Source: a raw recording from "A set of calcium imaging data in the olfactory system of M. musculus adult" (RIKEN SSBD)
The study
In vivo two-photon GCaMP imaging of sensory neurons and mitral/tufted (M/T) cells, comparing activity under different nasal airflows and odor dilutions.

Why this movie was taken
It is one of a series giving amyl acetate/valeraldehyde mixtures under continuous or periodic airflow (one artificial sniff per 0.6 s). Here the label indicates mixture 'AAval' at 1:100000 (proportions unknown) under continuous airflow; the odor itself may be pulsed. The structures are inferred to be M/T dendrites in glomeruli; GCaMP variant not recorded. Both panels show the same 509 x 24 µm strip, 0.66 µm per pixel, enlarged 3x. Top: fluorescence (gray), fixed contrast, lightly smoothed. Bottom: dF/F against the mean of 41-46 s, 4 µm blur: black no change, red +30%, yellow +80%, white +150% or more, blue -25%, cyan -50%. The 188 frames, 0.106 s apart, each average 3 scans and cover 41.0-60.8 s of a 315 s recording. Stimulus times are not recorded; the first of six presentations is inferred to start at about 48 s, from signal timing in sampled trials of the series. No motion or bleaching correction; detector offset not subtracted. Not chosen for its content, so it may be uneventful.

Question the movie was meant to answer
Does fluorescence in this strip change around the inferred odor time under continuous airflow, and if so where, when and in which direction?

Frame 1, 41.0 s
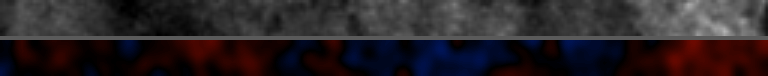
The strip probably crosses several glomeruli of the olfactory bulb, since mouse glomeruli are typically 50-100 µm wide and it spans 509 µm. In each glomerulus, axons of sensory neurons sharing one odorant receptor release glutamate onto the apical tufts of a private set of mitral and tufted cells. Depolarization and spiking let calcium into those tufts, and GCaMP reports it. Periglomerular and short-axon cells inhibit both the terminals and the tufts, so an odor can raise calcium in some glomeruli and lower it in others. Sniffing normally packages this input into bursts. Continuous airflow removes the artificial sniff rhythm, so the experiment asks what a dilute amyl acetate/valeraldehyde mixture evokes without it.

The tufts are now in their pre-odor state, about 7 s before the inferred onset. The neuropil forms mottled patches separated by dimmer zones, brightest at one end, which may reflect denser dendrites, more indicator or higher resting calcium. That bright patch sits modestly above its 41-46 s mean, while much of the mid-strip neuropil sits slightly below. These weak, opposing deviations probably reflect spontaneous, locally shared activity, although noise or slight tissue motion could contribute; one frame cannot separate them.

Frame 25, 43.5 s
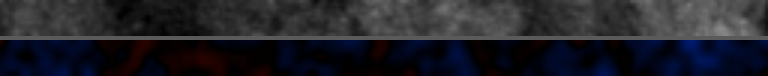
The tufts remain in their pre-odor state, with no sustained rise or fall. Instead, small calcium fluctuations come and go within about half a second, and their extent follows the anatomy. The mid-strip neuropil, roughly 110 µm wide, rose about 9% at 41.7 s, fell to about 10% below its mean near 42.3 s almost as one block, was back at baseline by 42.5 s and rose again by about 7% at 42.9 s. The brightest patch rose with it at 41.7 s but did not follow the later swings, and the dimmer end had its own rise earlier, at 41.4-41.6 s.

Changes that fill one patch and mostly spare the others are what separate glomeruli would give: tufts in one glomerulus share receptor input and are coupled electrically and by spilled glutamate, as known from other work. This makes pixel noise alone a poor explanation and weakens the case for uniform tissue motion, though uneven axial shifts remain possible. The one shared peak could be chance or a common input. The bright end patch's earlier elevation was a passing fluctuation, now slightly reversed. An odor response will have to outlast or exceed this background.

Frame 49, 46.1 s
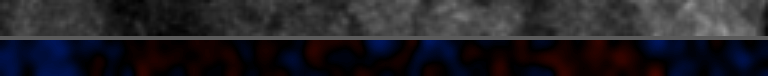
The tufts are still in their pre-odor state, but the mid-strip tufts have fired their largest burst so far. After sitting about 5-6% low around 44.0-44.4 s, calcium there rose about 8% at 44.6 s, returned to baseline and then burst to about 12% at 45.0 s, nearer 17% on the brightest strands. It dipped again by 45.7 s and is now back near baseline. The dimmer-end neuropil rose as a block by 6-8% near 44.3, 45.2 and 45.7 s, and is now below its mean. The brightest patch rose by 7-8% near 43.8 and 44.7 s.

These discrete, mutually out-of-step events support separate glomerular units, each with its own spontaneous bursts and lulls. The baseline mean includes the bursts, so a dip may be only the gap between them and need not be active inhibition. Within the mid-strip, the side away from the strands swings about two-thirds as far but closely in step with the rest, as one glomerulus with uneven dendrite density would do; two independent glomeruli should drift apart. Local axial motion remains possible. The 45.0 s burst sets the size an odor effect must beat.

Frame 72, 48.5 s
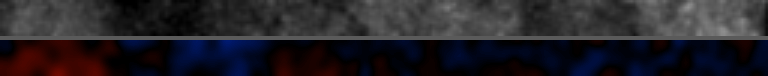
The tufts show no odor response yet, even as the inferred onset passes; that time is approximate, so odor may simply not have arrived. The clearest change is a longer lull in the mid-strip neuropil. It sat about 5% below its mean for most of 46.5 to 48.1 s, easing almost to baseline around 46.9-47.1 s, was deepest near 47.8 s at about 9% below, and was almost back by 48.5 s. Because the lull began over a second before the inferred onset, odor-driven inhibition is a poor explanation. Reduced ongoing input or local inhibition could probably produce it, as could slow axial drift. Bleaching should not reverse this way.

Meanwhile the brightest patch rose by about 7% as a block near 46.9 s, stopping at its own border, as a single glomerulus would, and then fell as far below its mean at 47.1-47.2 s. The dimmer-end neuropil rose near 47.7 s, together with the adjoining dark zone and tissue beyond it, then again alone at 48.5 s, by about 7%. The broader rise shows neighbors are not always independent: they may share input or move together.

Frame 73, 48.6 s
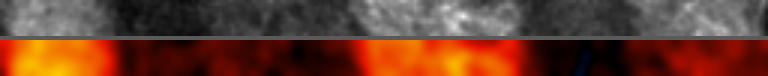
The odor response has probably begun: tufts in two separated patches filled with calcium within one 0.1 s frame. The dimmer-end neuropil jumped to about 56% above its mean and the mid-strip neuropil to about 44%, several times larger than any earlier fluctuation. The brightest patch rose by about 15%, and the zone beside it stayed at baseline. Such steep borders between active and quiet tissue fit receptor-specific glomeruli and make whole-field motion or a light artifact unlikely.

The abrupt rise implies that many dendrites in each patch depolarized nearly together, probably through synchronous sensory input amplified by glutamate spillover and electrical coupling among sister tufts. Within the mid-strip, the brighter strands gain a little more, about 50%, and the side beyond them a little less, in the same proportions as in the earlier spontaneous swings, so uneven dendrite density in one glomerulus explains this best. The dimmer-end rise at 48.5 s may have been the leading edge, but at about 7% it was no larger than that patch's spontaneous rises. Whether the response persists will test its odor origin.

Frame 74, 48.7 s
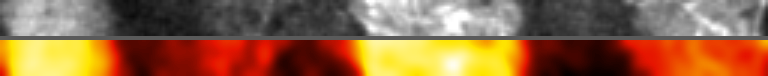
The odor response is still building and has recruited a third patch. Tufts at the dimmer end and in the mid-strip both passed about 100% above their means, gaining roughly as much as in the previous 0.1 s. Calcium is therefore still accumulating, although GCaMP's lag means firing may already have leveled off. The mid-strip gain peaks on already bright strands, near 150%, whereas the dimmer-end gain is more even.

The patch brightest at rest climbed from about 15-25% to roughly 40-50%, most strongly in its interior and along visible dendrites. Its later, smaller rise probably reflects weaker drive, perhaps from a receptor less sensitive to this mixture. Its high resting fluorescence also lowers dF/F.

Neuropil between the two strongest patches rose about 30%. Because tissue closer to the mid-strip rose less, stray light alone is a poor explanation; weakly driven dendrites probably contribute. The zone beside the third patch barely changed, so recruitment remains selective, with no clear inhibition.

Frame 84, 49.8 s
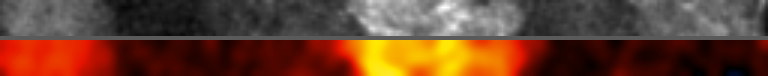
The tufts held their odor response for about a second, but in two waves rather than as a smooth plateau. Calcium peaked at 48.8-48.9 s, when the strongest mid-strip strands passed 150%, sagged by 49.1-49.3 s, and rose again near 49.5 s in all three patches together. By 49.8 s it was falling steeply: the mid-strip to about 65%, the dimmer end to about 33% and the patch brightest at rest almost to baseline. That patch also lost the largest share of its signal in the first sag, from about 57% to 13%, consistent with weaker drive.

A rebound before the final fall implies renewed depolarization, probably from pulsed receptor input. The peaks are 0.5-0.6 s apart, close to the series' artificial-sniff period. Leftover sniff-like airflow is nevertheless a weak explanation, because the pre-odor tufts show none of the 0.6 s rhythm that dominates them in the periodic-airflow recordings of this strip. All three companion recordings show the same pair of waves, so pulsing in the odor delivery itself is the simpler possibility. Local inhibition could also carve the dip. Quiet zones changed little, arguing against a brightness artifact, though axial motion could exaggerate the swings.

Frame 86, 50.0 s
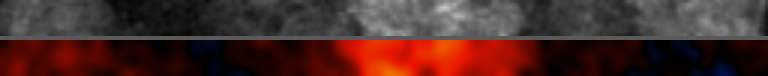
The tufts are clearing calcium as their drive wanes, and the patches do so at different rates. Over about 0.2 s the dimmer end fell from about 33% to 11% above its mean, while the mid-strip fell from about 65% to 31%, keeping about half its signal. If both contain the same indicator, its off-rate alone cannot hold the mid-strip up. Its dendrites probably still receive some input or extrude a larger calcium load more slowly. Calcium remains fairly even across that patch, with slightly more on the strands that responded most.

The patch brightest at rest is back at its mean, and just below it in places. Lateral inhibition or a post-burst pause in firing could do this, but the dip is no larger than its pre-odor fluctuations.

This fall could be odor offset or only another trough. If input recurs every 0.6 s, calcium should rise again at about 50.1 s.

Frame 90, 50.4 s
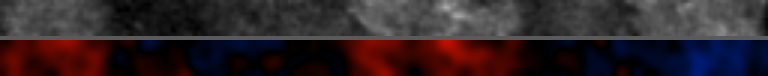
The tufts' odor response is ending, but not as a simple decay. Mid-strip calcium paused at roughly 30% above its mean from 50.0 to 50.2 s, then fell within 0.2 s to about 11%. The dimmer end instead crept up from 11% to 17% by 50.2 s and has eased back to about 10%, so it now matches the mid-strip. The pause supports residual input over slow calcium extrusion alone, because extrusion should not stop and then speed up.

The expected rise near 50.1 s came at most as a weak third pulse: a pause, a small climb, and a brief lift of about 7% in the patch brightest at rest. All are close to background size, so the 0.6 s rhythm remains unproven.

That last patch then sank about 6% below its mean, almost as a block. Lateral inhibition, a post-burst lull or a fall in its excitatory input is possible, but a single dip of this size matches the pre-odor ones, and axial motion could contribute.

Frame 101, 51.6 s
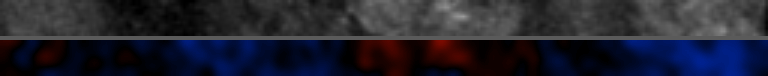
The tufts have largely ended their shared odor response, leaving weak activity in two patches and a lowered signal in the third. Mid-strip calcium neared baseline at 50.6 s, rose again to about 12-13% across the whole patch by 50.9 s, then fell, partly recovered near 51.4 s and is now about 4% up, mainly on the strands. This rebound is no larger than the 45.0 s burst, but the patch averaged about 7% high for over a second, unlike any pre-odor second. The return from baseline rules out simple indicator decay. All the companion recordings show a similar mid-strip tail, so residual odor is a good candidate; small transients just after an odor have been attributed to incomplete clearance from the nose (PMC6597857).

The dimmer end was falling while the mid-strip rebounded, rose about 9% near 51.2 s and is now at baseline. These mismatched times argue against one airflow rhythm pacing all patches now.

The patch brightest at rest stayed about 7-8% below its mean until 51.0 s, touched slightly above it at 51.3 s, then sank to 10% below. Over the interval it averaged about 5% low, more than at any comparable stretch before the odor. Withdrawn excitatory drive or inhibition is possible; axial motion remains open.

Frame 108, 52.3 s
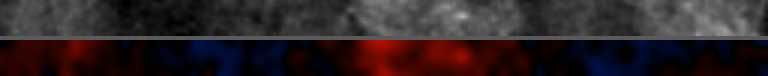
The mid-strip tufts have fired a new, discrete burst after going quiet. The activity lingering after the odor had ended by 51.8 s, and the patch sank about 7% below its mean at 51.9 s. It then rose weakly at 52.1 s and reached about 11% by 52.2-52.3 s, stopping sharply at its borders. The rise was first strongest on the strands and the side beyond them, then spread evenly to the other side. Fresh depolarization is needed, probably from renewed receptor input or recurrent excitation among sister tufts. The burst is no larger than the one seen before odor at 45.0 s, so it may simply be spontaneous; whether odor drives it, over 3 s after the response began, is unclear.

The dimmer end changed little, rising about 6% at 52.3 s.

The patch brightest at rest stayed 3-9% low until 52.2 s, then recovered to baseline as the mid-strip rose. Immediate inhibition driven by the mid-strip should have deepened this dip, so fading inhibition or returning input fits better; axial motion remains possible.

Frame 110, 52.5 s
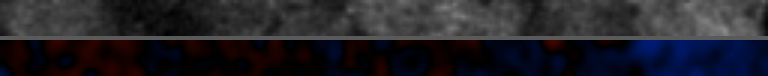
The mid-strip tufts have ended their burst almost as abruptly as it began: calcium fell from about 10% above its mean to 4% in one frame and to baseline by 52.5 s, with even the strongly responding strands quiet. The shared input or recurrent excitation was evidently too brief to sustain firing. Proportionally this is faster than the fall after the main odor response, so slow calcium extrusion was not the limit here. It also leaves room for brief axial motion to have inflated the burst.

The patch brightest at rest sank again, to about 7% below its mean, as a block stopping at its inner border. Because this dip follows the mid-strip burst by 0.2-0.3 s, delayed lateral inhibition is possible, although similar dips came without such a burst. A renewed fall in its own ongoing input fits equally well.

The dimmer end also subsided, to about 2% above its mean. All three patches falling together suggests a common drop in input or slight tissue motion.

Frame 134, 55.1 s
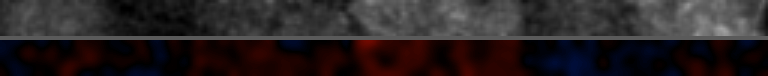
The tufts have settled back into patch-by-patch fluctuation, with no sustained excitation left. The mid-strip patch sank to about 5-6% below its mean around 53.0-53.6 s, like its pre-odor lulls, was near baseline at 53.8 s, and burst to about 10% at 54.1-54.2 s. That burst was gone by 54.3 s, and a weaker rise of about 5% is present now. These are ordinary sizes for this patch before odor, so spontaneous activity amplified among sister tufts probably suffices. Its source is unclear: blocking the olfactory nerve left spontaneous firing in the rat bulb unchanged (PMC3166066), whereas plugging a nostril lowered resting glomerular calcium in awake mice (PMC13116878).

The 54.2 s burst was weaker beyond the bright strands, but by the patch's usual proportion, and the two sides rose and fell together, as in one glomerulus.

The dimmer end rose alone by about 8% at 52.9-53.1 s, while the mid-strip was low, so shared motion explains that moment poorly. The patch brightest at rest regained and briefly passed baseline at 53.2-53.3 s, fell to 7-8% below by 53.9-54.1 s, before the mid-strip burst, and recovered as the burst peaked. That order weakens the suggestion that mid-strip activity inhibits it.

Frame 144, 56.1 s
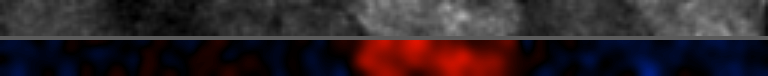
The mid-strip tufts have fired another discrete burst, confined to their own patch and the largest since the odor response. After the weak rise at 55.1 s, calcium there sank to about 6% below its mean by 55.4 s, recovered by 55.6 s, edged up at 55.9-56.0 s and then climbed to about 17% by 56.1 s, nearer 25% in places. Both sides joined, including tissue away from the bright strands, as one glomerulus would.

Neighboring neuropil and the patch brightest at rest stayed near or slightly below baseline, making shared motion a poor explanation. The dimmer end had its own brief rise of about 8% at 55.2-55.3 s, just as the mid-strip fell, then dipped, again showing independent input.

Spontaneous activity amplified among sister tufts remains probable. This burst exceeds the 12% one seen before odor, but the earlier two after the response did not, so lingering odor or raised excitability has only weak support; the short pre-odor sample cannot decide. The irregular spacing of the bursts, roughly 2 s, does not suggest 0.6 s pacing.

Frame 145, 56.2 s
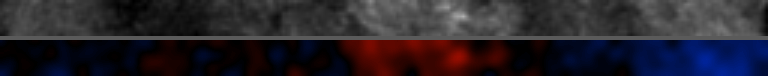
The mid-strip tufts are already past the peak of their burst, while the patch brightest at rest has lost calcium signal almost as a block. Mid-strip fluorescence fell by half in one frame, from about 17% to 8% above its mean. The side beyond the bright strands lost proportionally most, dropping to about 4%, while the strands themselves kept about 11%, so their dendrites probably receive stronger or longer-lasting input.

The patch brightest at rest went from about 4% to about 9% below its mean in one frame. As at 52.5 s, this dip trails a mid-strip burst, which keeps delayed lateral inhibition through short-axon or periglomerular cells possible. However, at the 54.2 s burst this patch was recovering rather than dipping, and other dips came without a burst, so a lapse in its own input is at least as plausible. Slight axial motion could also produce so rapid a drop, though it would have to spare the neighboring dim zone, which barely changed.

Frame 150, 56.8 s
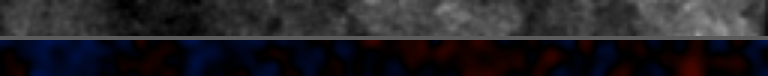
The mid-strip tufts have ended their burst and passed through a brief lull, while calcium in the patch brightest at rest recovered. Mid-strip calcium fell from about 8% above its mean to just below it in one frame, sank to about 5-7% below by 56.5-56.6 s, and is now slightly above baseline. Feedback inhibition from periglomerular cells or a post-burst pause in firing could produce this undershoot, though earlier lulls were similar. A fall from peak to baseline in 0.2 s is faster than many GCaMP variants decay, so local axial motion may have exaggerated the burst.

The patch brightest at rest deepened to about 11% low at 56.4 s, then returned near baseline by 56.5 s and edged above it at 56.6 s while the mid-strip was lowest. Those opposite movements argue against uniform motion. The dip's lifting just after the burst fits transient lateral inhibition, but also independent input. The dimmer end only fluctuated near or slightly below its mean.

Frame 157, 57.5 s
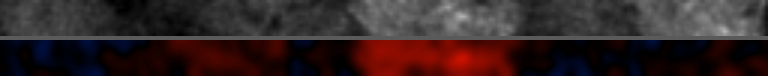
The mid-strip tufts have fired another burst, among the largest since the odor response ended, after a weak false start. Calcium there rose about 5% at 56.9 s, slipped to about 6% below its mean by 57.2 s, then climbed within about 0.3 s to roughly 16% above it, almost evenly from the strands to the rest. Both sides joined, and the rise stopped at the patch borders. Spontaneous activity amplified among sister tufts remains probable, with lingering odor possible but unsupported by any raised level between bursts. The gap of about 1.4 s since the previous burst adds no support for 0.6 s pacing.

Neuropil between the mid-strip and the dimmer end also rose about 6%, separated from the mid-strip by a quieter gap, while the dimmer end stayed slightly below baseline. That supports weakly driven dendrites there with input of their own, rather than stray light.

All three patches dipped together before the burst, suggesting shared input loss or axial motion. The patch brightest at rest recovered as the mid-strip fired, which fits poorly with immediate lateral inhibition.

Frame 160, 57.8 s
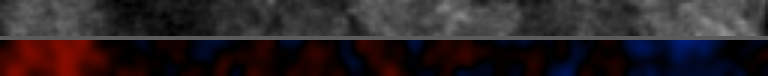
The mid-strip tufts have ended their burst, and activity has passed to the dimmer end. Mid-strip calcium fell by about half in 0.1 s. The bright strands stayed about 8-11% above their mean until 57.7 s, after one side had neared baseline, and by 57.8 s the whole patch was quiet. That order again suggests that the strand dendrites receive stronger or longer-lasting input.

The dimmer-end tufts rose over the same 0.3 s, from slightly below their mean to about 12%, in small steps and then a larger jump that stopped near their inner border. This is their largest rise since the odor response ended. It probably reflects spontaneous activity in a separate glomerulus; one handover does not show that the mid-strip had been suppressing it.

The patch brightest at rest held near baseline until 57.7 s, then slipped only about 4% below its mean, mostly on its inner side. That is within its usual fluctuation and gives lateral inhibition no further support. The dimmer end rising while the other two fell excludes uniform motion, though not a slight tilt.

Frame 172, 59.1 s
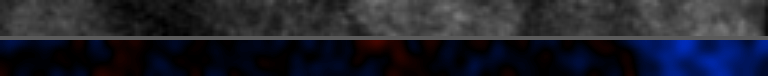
The tufts have returned to a quiet state, except that the patch brightest at rest has entered a deep lull. The dimmer-end burst ended within about 0.2 s, and the mid-strip tufts fired no clear burst for the rest of the interval. They sat slightly below their mean at 58.0-58.3 s, rose about 5% at 58.6 s and dipped about 6% at 58.8 s.

The patch brightest at rest recovered to slightly above its mean at 58.0 s, slipped about 9% below by 58.4 s, was almost back at 58.6 s, then fell in steps to about 11% below as a block ending at its inner border. No mid-strip burst preceded this dip, further weakening the idea that mid-strip activity drives it by lateral inhibition. Lost ongoing input or inhibition from elsewhere is probable. Its dendrites also look less distinct than at 58.0 s, as they would if they held less calcium or if the tissue moved axially; but fine structure in the other patches is no less distinct during such dips, so a shift would have to be confined to this patch.

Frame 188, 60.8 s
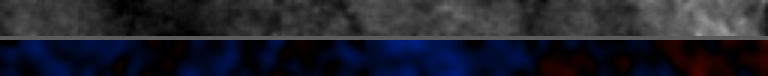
The tufts end in a state close to their pre-odor one, with small fluctuations that reverse within a fraction of a second and no new burst. The patch brightest at rest had left its lull by 59.4-59.5 s, reaching about 5% above its mean, then fell to its lowest point of the recording, about 13% below, at 59.8 s, and is slightly above its mean again now. Its dendrites sharpen with each recovery and blur with each dip. A small axial shift would do this, but so would dendrites losing and regaining calcium, and other patches keep their detail during the dips.

The mid-strip tufts rose about 5% at 59.5 and 60.4 s, then fell about 6% below their mean. The dimmer end's weak rise at 60.0 s reversed by 60.3 s.

Across the recording, the one change far beyond background is the calcium rise in three patches from about 48.6 s, mostly over by 50.4 s. It is probably the odor response. In the patch brightest at rest it was followed by a small, uneven decrease, about 5% from 50.5 to 52.3 s and about 3% on average since 55 s. The companion recordings show the same sequence in this patch, so reduced drive or inhibition after the response is likely to be real, though its mechanism is not shown. The origin of the mid-strip bursts remains open.

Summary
Each glomerulus gathers sensory axons sharing one odorant receptor onto the apical tufts of its own mitral and tufted cells, where GCaMP reports calcium entering during depolarization. The strip probably crosses at least three glomeruli. From 41.0 to 48.5 s their tufts fluctuated by roughly 5-12%, mostly patch by patch, with a mid-strip burst of 12% at 45.0 s. At 48.6 s the dimmer-end and mid-strip tufts abruptly filled with calcium. By 48.7 s both had reached about 100% above their means, and the patch brightest at rest about 40%. Calcium peaked at 48.8-48.9 s, sagged, rebounded near 49.5 s and mostly cleared by 50.4 s, leaving a weak mid-strip tail to about 51.6 s. Synchronous receptor input, amplified among sister tufts, probably drove this. Intervening tissue rose less, and some barely changed. Afterwards the mid-strip fired brief bursts of 10-17%, at 52.2, 54.2, 56.1 and 57.5 s, and the dimmer end one of 12% at 57.8 s. The patch brightest at rest stayed slightly lowered, with dips of 7-13%. By 60.8 s only small fluctuations remained.

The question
Yes: fluorescence rose in three patches from 48.6 s, close to the inferred odor time. The 48.7 s frame shows it best, against 41.0 s as the pre-odor state. The dimmer end and mid-strip responded strongly, the patch brightest at rest less, and the neuropil between the two strong patches by about 30%. The rise was mostly over by 50.4 s. A much smaller decrease followed in the patch brightest at rest only, averaging about 5% from 50.5 to 52.3 s, then smaller and uneven. The movie answers where, when and in which direction clearly. Odor as the cause is well supported but not proven, since stimulus times are missing: the same three patches respond within 0.3 s of this time in three companion recordings of the strip. Under continuous airflow the pre-odor tufts lack the 0.6 s rhythm that dominates them under periodic airflow, yet the odor response is similar in both.

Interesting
1. All three patches responded in two waves, near 48.9 and 49.5 s, and so they did in every companion recording, with continuous or periodic airflow. Because the 0.6 s rhythm is absent before odor here, pulsed odor delivery is more likely than residual sniff-like flow; local inhibition could also carve the dip. The waves are fairly certain, the cause is not. Record odor concentration and airflow at the nose, vary the sniff period, and image receptor axons alongside the tufts.

2. The patch brightest at rest fell below its mean after its odor response, here and in the companions. Confidence that it is real is moderate: it is small, and axial motion is not excluded, although other patches keep their fine structure during its dips. Dips did not follow mid-strip bursts more reliably than chance would give. In other work, suppressed mitral/tufted calcium nearly always came with reduced glutamate input (PMC8059884), and strong lateral inhibition was rare (PMC6367436). Image glutamate with calcium, add a calcium-independent reference label, and silence short-axon cells or block GABA receptors.

3. The mid-strip tufts fired irregular bursts both before and after the response; only those at 56.1 and 57.5 s exceeded the largest pre-odor one. They are probably neural, since they stop at patch borders, and may be spontaneous rather than due to lingering odor. Whether receptor input or the bulb itself drives them is unknown. Compare longer baselines, blank trials and all six presentations, with motion correction.

